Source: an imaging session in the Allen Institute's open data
# Inhibitory cells of visual cortex in a mouse that works, quits, and then sees the flashes stop

For an hour, a striped pattern flashed in front of a mouse every three quarters of a second. Then the flashes stopped. Within seconds, 156 of the 537 inhibitory neurons recorded in its primary visual cortex became more active than in any ten-second stretch of that hour. Many had answered each flash with only a small dip, which gave little hint of the level they could reach.

These cells lay mostly in the upper 200 µm of cortex. Below them, most inhibitory cells behaved differently. They were excited by the flashes, responded strongly only when the mouse ran, and formed a map that appears to reflect where the stripes lay. The mouse added an experiment of its own: it caught nearly every change in the pattern for 23 minutes and then quit, while the same stimuli continued.

## The circuit and the experiment

Cortical inhibition comes from several families of cells. Parvalbumin (PV) cells inhibit the cell bodies of excitatory neurons, and somatostatin (SST) cells inhibit their dendrites. VIP cells mainly inhibit other inhibitory cells, especially SST cells, which inhibit them in return. Lamp5 and Sncg cells are further families common near the surface. In this mouse, a female of nearly four months, the calcium indicator jGCaMP8s was targeted to all inhibitory families. They cannot be told apart here, so any family name attached to a result is an inference.

Eight planes, each 400 µm square and lying 32 to 300 µm deep, were imaged about 11 times a second. They span layer 1 and layers 2/3. Activity is given as ΔF/F, the change in fluorescence as a percentage of a cell's baseline.

The mouse was at an early stage of training in change detection, before natural pictures are introduced. A stationary grating appeared for 250 ms, followed by a 500 ms gap. After several repeats it turned by a right angle, and a prompt lick earned water. There were four gratings, at 0°, 90°, 180° and 270°, and 4,798 flashes. The mouse was free to run on a disc.

In the first 23 minutes it caught 101 of 106 changes, typically within 0.40 s, and began licking on only 6% of repeated flashes. Afterwards it caught 5 of 170. It had received about 1 ml of water by the time it quit and ignored 10 of the 15 free drops that followed, so it was probably sated. It kept running in bouts, for 59% of the time compared with 90% before.

## Flash cells dominate at depth, and gap cells lie mostly shallow

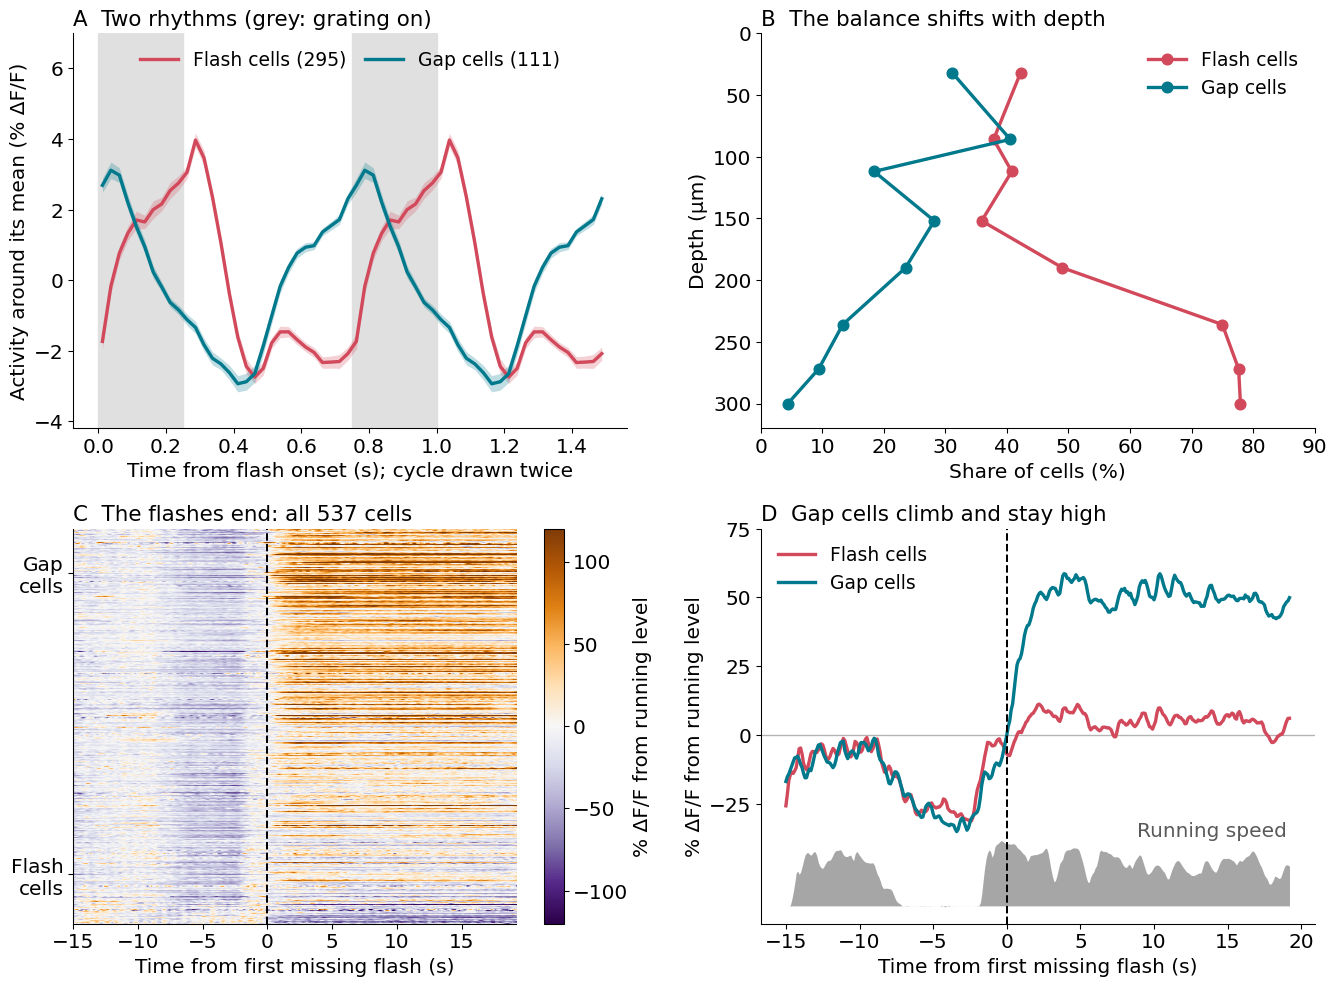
Almost every cell, 521 of 537, followed the flash rhythm more closely than chance, although the typical swing was only 6.5% ΔF/F. Two opposite patterns stood out (panel A). In 295 cells (55%), here called flash cells, activity rose with the grating and peaked about 0.29 s after its onset. In 111 cells (21%), the gap cells, activity climbed during the gap and fell once the next grating appeared. The remaining 131 lay between these patterns, which are the two ends of a continuum.

The balance changed steeply near 200 µm (panel B). From 32 to 152 µm, 39% of cells were flash cells and 29% were gap cells. From 236 to 300 µm the shares were 77% and 9%. Stricter removal of the glow from surrounding axons and dendrites, the neuropil, cut the flash cells' shares to 27% and 63% but preserved the gradient.

The end of each flash left its own mark. In 63% of cells, activity was lowest 150 to 250 ms after the grating vanished, a trough that the neuropil shared. Another pattern appeared in 23 cells, which peaked twice, at the grating's appearance and at its disappearance. Fifteen of them lay at 190 or 236 µm.

Only 16 cells ignored the rhythm. They tended to be dim and noisy, and 15 of them changed their activity with running. Truly unresponsive cells were therefore very rare, though a cell that never fired might not have been detected.

Other work suggests who these cells are. Responsive PV and SST cells are almost always excited by gratings, Sncg cells are suppressed, and VIP and Lamp5 cells are mixed (Bugeon et al., 2022, PMC9279161). In mice trained on this task, VIP cells ramp up between familiar pictures, fall at each onset, and climb further when a picture is omitted (Garrett et al., 2020, PMC7043888). The flash cells are probably rich in PV and SST cells, and the gap cells in VIP and Sncg cells. This session shows that ramping is already present at the grating stage. The ramp need not be learned, since recovery from inhibition after each flash would produce the same shape.

## When the flashes end, the upper cells surge

Imaging continued for 20 seconds after the last grating, presumably with a blank screen (panels C and D above). During that time 197 cells (37%) rose above every ten-second stretch of running in the previous 20 minutes. Their median rise was 52% ΔF/F, about eight times the typical swing caused by a flash. The rise began about when the next flash was due, was half complete 0.75 s later and was nearly complete by 2 s. It had barely faded when the recording ended.

A cell's behaviour during the flashes predicted what it did afterwards. Of the gap cells, 62% surged, as did 56% of the intermediate cells and only 18% of the flash cells. Half the cells between 86 and 190 µm surged, against 19% of deeper ones. Meanwhile 74 cells fell below their running range, and 65 of these were flash cells.

Running alone does not explain the surge. The mouse had set off about two seconds earlier, but no other start brought such a rise, and speed was similar to that in the comparison stretches (38 against 35 cm/s). The mouse also licked, perhaps at a free drop delivered shortly before. But the plateau outlasted the licking, and earlier bouts of licking while running barely raised these cells. Their raw fluorescence rose by 17%, against 5% in the neuropil around them.

Two observations show that absence of the grating is not the whole story. In the 20 seconds before the task began, also without flashes, the same cells were only about 7% ΔF/F above their early-task running level. And three times in the last six minutes they rose by 15 to 22% while the flashes continued, perhaps in bursts of arousal.

Release from inhibition probably contributes. VIP cells are known to be suppressed by high-contrast gratings, opposite to SST cells (Millman et al., 2020, PMC7591255). If gap cells need about two seconds to recover, a half-second gap would reveal only the foot of their climb. But a simple return to the level seen before the task would give only a small part of the surge. The rest may reflect arousal at the broken routine, or a rebound after an hour of stimulation. This happened once, so it cannot establish that the cells signal a violated expectation.

## Running lifts nearly every cell and strengthens the flash response

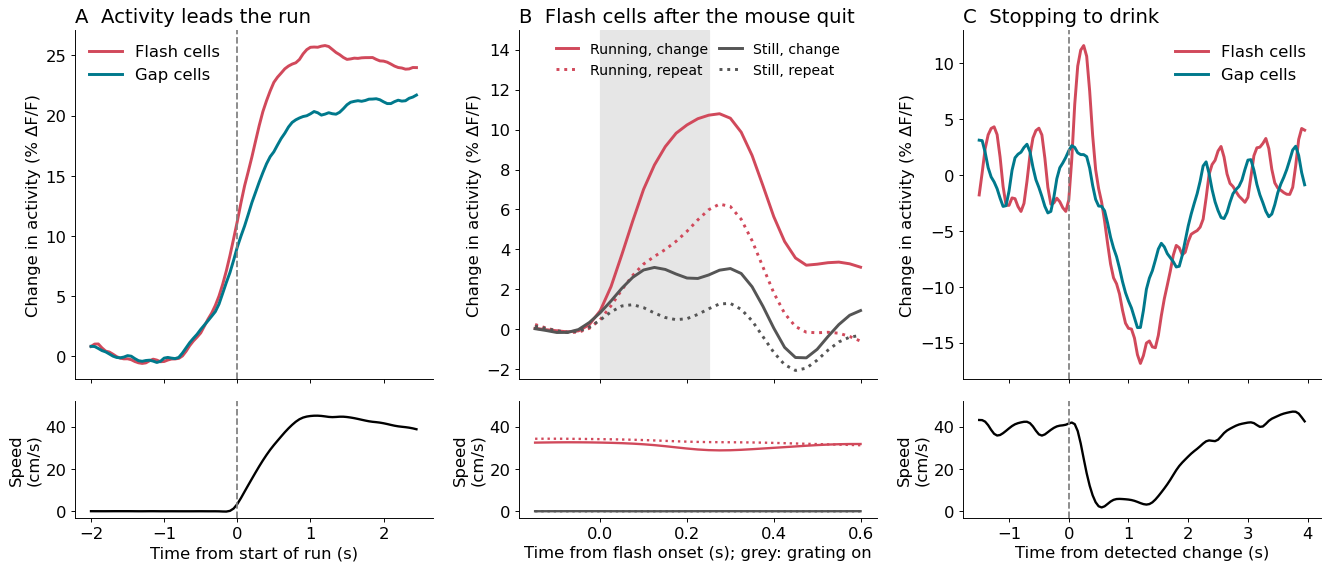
In the second half of the session, when the mouse alternated between running and standing, 502 cells (93%) were more active during running and only 14 were less active. The median difference was 19% ΔF/F, three times the typical flash swing. Both groups and all depths took part.

The cells moved before the disc did (panel A). Across 133 starts, population activity began to rise about half a second ahead of speed, and 300 cells had risen while the disc was still stationary. Visual motion or jolting from the run itself cannot account for that lead. A central signal that prepares movement is more likely, although small postural adjustments were not measured.

Running also determined how strongly the flash cells responded (panel B). After the mouse had quit, a repeated grating raised them by an average of 5.5% ΔF/F during running and 1.1% during sustained stillness. For equal numbers of flashes, 284 cells were reliably excited during running and 67 during stillness. Suppression went the other way, appearing in about 65 cells during running and about 175 during stillness. The dip in the gap cells themselves was about 2.5% in both states. Running thus tipped the population's answer to a grating from mainly suppression to mainly excitation, while leaving the gap cells' dip much the same.

A simple account of locomotion holds that VIP cells switch on and silence SST cells. That predicts a sizeable group that running suppresses, yet even with stricter removal of the neuropil only 35 cells (7%) behaved that way. The result agrees with reports that VIP, SST and PV cells all increase their activity with running during visual stimulation (Pakan et al., 2016, PMC5030095). Acetylcholine and stronger local excitation probably both contribute. The gap cells' steady dip is harder to explain: if flash cells alone caused it, it should have shrunk when their response did.

## After a reward, inhibitory activity falls with the stop

Each successful detection produced a brief peak in the flash cells, followed by a deep trough in both groups (panel C above). Between 0.75 and 1.5 s after the change, 481 cells (90%) were below their previous level, by a population median of 13% ΔF/F.

This looks like a reward signal, but the mouse also braked from about 40 to 4 cm/s to drink. When it stopped spontaneously later in the session, activity fell by a similar amount, about 12% at the same delay and 15% a little later. Largely the same cells fell furthest in both cases (rank correlation 0.60). Withdrawal of the running drive is enough to explain most of the trough.

Only about two dozen cells stayed raised while the mouse drank. Reward is known to activate many VIP cells across the cortex (Szadai et al., 2022, PMC9683790), so this is a small number. In a mouse that runs this hard, the loss of running drive may conceal reward responses in other cells.

## A changed grating stands out even when the mouse ignores it

While the mouse worked, flash cells answered a changed grating about twice as strongly as a repeated one, 12.6% against 6.0% ΔF/F. In all, 225 cells responded more to the change.

Most of this advantage survived quitting. On 55 later changes, the mouse kept running and did not lick, yet the responses were 10.4% against 5.5%. Even in the standing mouse they were 3.0% against 1.1% (panel B above). In the running mouse, the extra response was gone by the next flash.

The circuit therefore continued to mark changes that the animal no longer acted on. The likely mechanism is adaptation: inputs carrying the repeated orientation weaken, and a new orientation arrives through rested ones. The somewhat larger response during work could reflect attention, the abrupt braking, or slow changes in the recording.

## The response changes its timing as the mouse quits

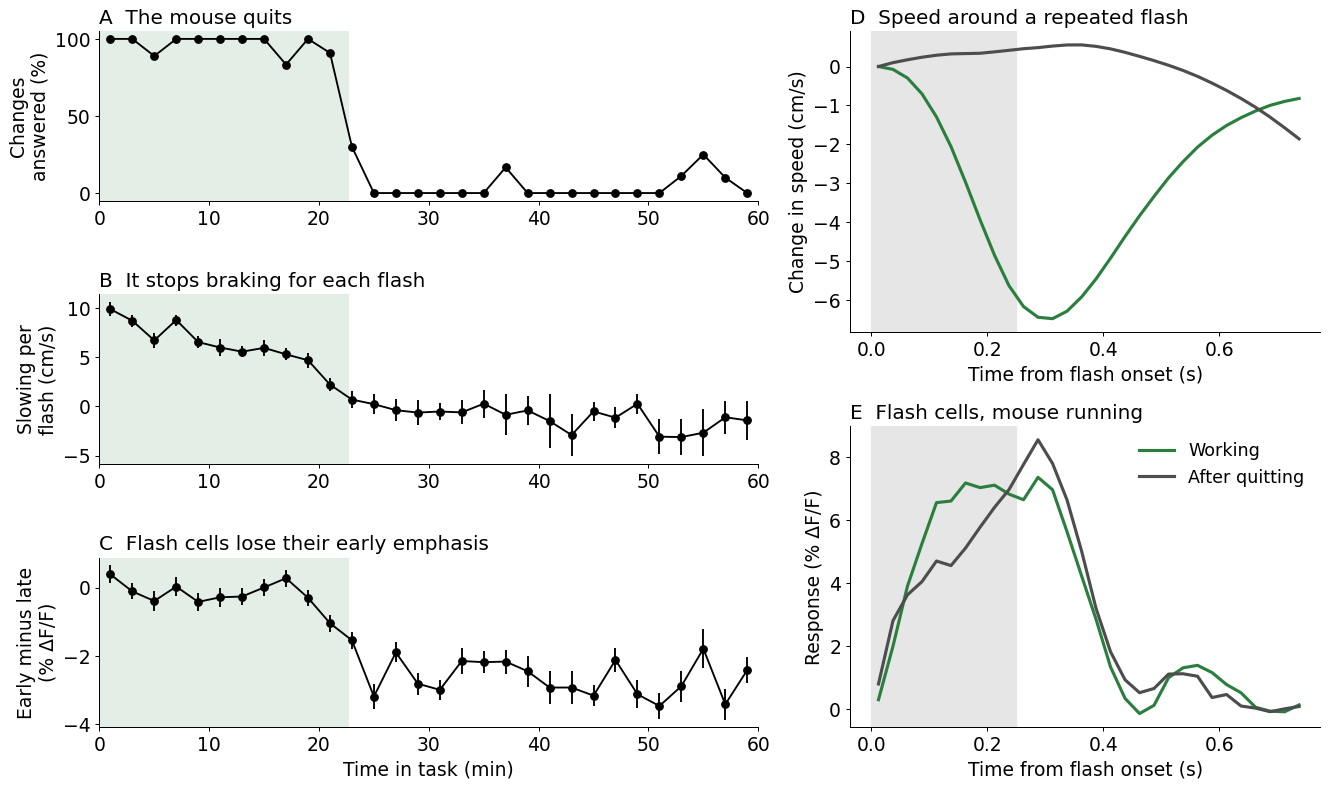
The working mouse did something the task did not require. It slowed at repeated gratings by about 6 cm/s, reaching its lowest speed 0.3 s after onset, and then sped up again (panel D). It appeared to prepare a stop at every flash and cancel it when nothing had changed. This braking faded over the working period, from about 10 cm/s at first, and was gone once the mouse quit (panels A and B). It had already shrunk below 2 cm/s in the last two minutes of work, while the mouse still caught 11 of 13 changes.

The flash cells changed around the time of quitting (panels C and E). During running, their overall response to a repeated grating was about equal before and after quitting, but its shape differed. In the working mouse it rose quickly to a plateau. Afterwards it built gradually to a late peak. The early part, at 0.1 to 0.2 s, fell from 6.8% to 5.0% ΔF/F. The late part, at 0.25 to 0.35 s, grew from 6.7% to 7.7%. Three quarters of flash cells shifted in this direction, and so did the neuropil.

Movement accounts for some of this, because flashes with harder braking had a stronger early emphasis (correlation 0.30). Yet about four fifths of the shift remained among flashes with similar speed and no braking.

Slow drift is a more serious rival. Nearly a third of the cells brightened by more than half over the hour, probably in part because the tissue moved relative to the focus. However, the shift also appeared in cells of stable brightness. It took about six minutes, whereas the drift spread over more than twenty. A step at the time of quitting described it somewhat better than the drift did, accounting for 78% of its minute-to-minute variation against 72%.

One guess is that feedback from areas preparing the response recruits inhibitory cells early in each flash, when the decision must be made. A general fall in arousal with satiety would also fit, and a single transition cannot separate the two.

## Inhibitory cells map a difference the task never asks about

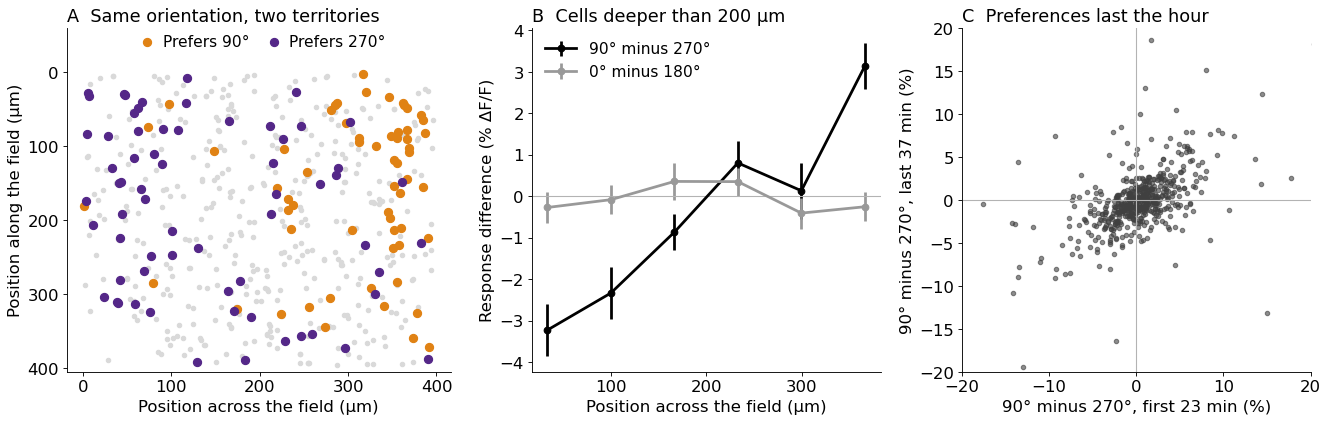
Orientation preferences were modest. They were reliable in 122 cells (23%), and the typical flash cell responded about 1.4 times as strongly to its better orientation.

Unexpectedly, just as many cells, 125, distinguished the 90° grating from the 270° grating. These have the same orientation and presumably differ only in where the light and dark stripes fall. The mouse never had to tell them apart. Yet a single flash could be assigned to one or the other from population activity with 92% accuracy on held-out trials, compared with 83% for orientation itself. Shuffled labels gave 50%. This sensitivity was commoner at depth, in 37% of the deep cells and 13% of the shallow ones.

The preferences were arranged in space (panels A and B). In one outer third of the field, 38 of 42 selective cells preferred 270°. In the opposite third, 45 of 56 preferred 90°. The gradient ran the same way in all eight planes, whereas orientation preference showed almost none.

The map was clearest in the neuropil, where preference correlated with position at 0.88, against 0.42 in cell bodies. The neuropil alone identified the grating on 96% of flashes, so part of the cells' map may be borrowed from their surroundings. Full subtraction of the neuropil signal left a correlation of 0.34, and subtracting a fifth more nearly erased it. Still, the gradient persisted in the brightest cell bodies, and after full subtraction it remained in flash cells but hardly at all in gap cells, which suggests that the flash cells carry it themselves.

Preferences were also stable (panel C). Of 83 cells that favoured 90° or 270° while the mouse worked, 79 leaned the same way after it quit. For orientation, 75 of 81 did. The early population pattern still identified the orientation of 86% of later flashes seen during running.

The map is probably an imprint of the stripes on the cortex's map of visual space. Cells a few hundred micrometres apart view neighbouring places, so one group may face a dark stripe while the other faces a light one. Inhibitory cells that pool nearby excitatory neurons would average away their mixed orientation preferences but keep a shared bias for position. Mouse visual cortex also has patches favouring light or dark (Tring et al., 2022, PMC9072422), which could contribute.

The other pair, 0° and 180°, separated only 42 cells and formed no such gradient. Those stripes may have fallen less favourably on this patch of cortex, or eye movements may have blurred their position. Neither receptive fields nor eye position were available to check.

## What the session adds

In this one mouse, inhibition in the upper visual cortex had a shared component and a divided one. Running raised nearly all cells together, and stopping to drink lowered them together. The gratings divided them, exciting most deep cells while briefly suppressing many shallow ones. When the mouse lost interest in the task, the cells' preferences and their response to change stayed largely intact, while their timing shifted. The largest sustained response appeared only when the stimulus ended, which shows that the flashes had explored only a small part of the range of many upper cells.

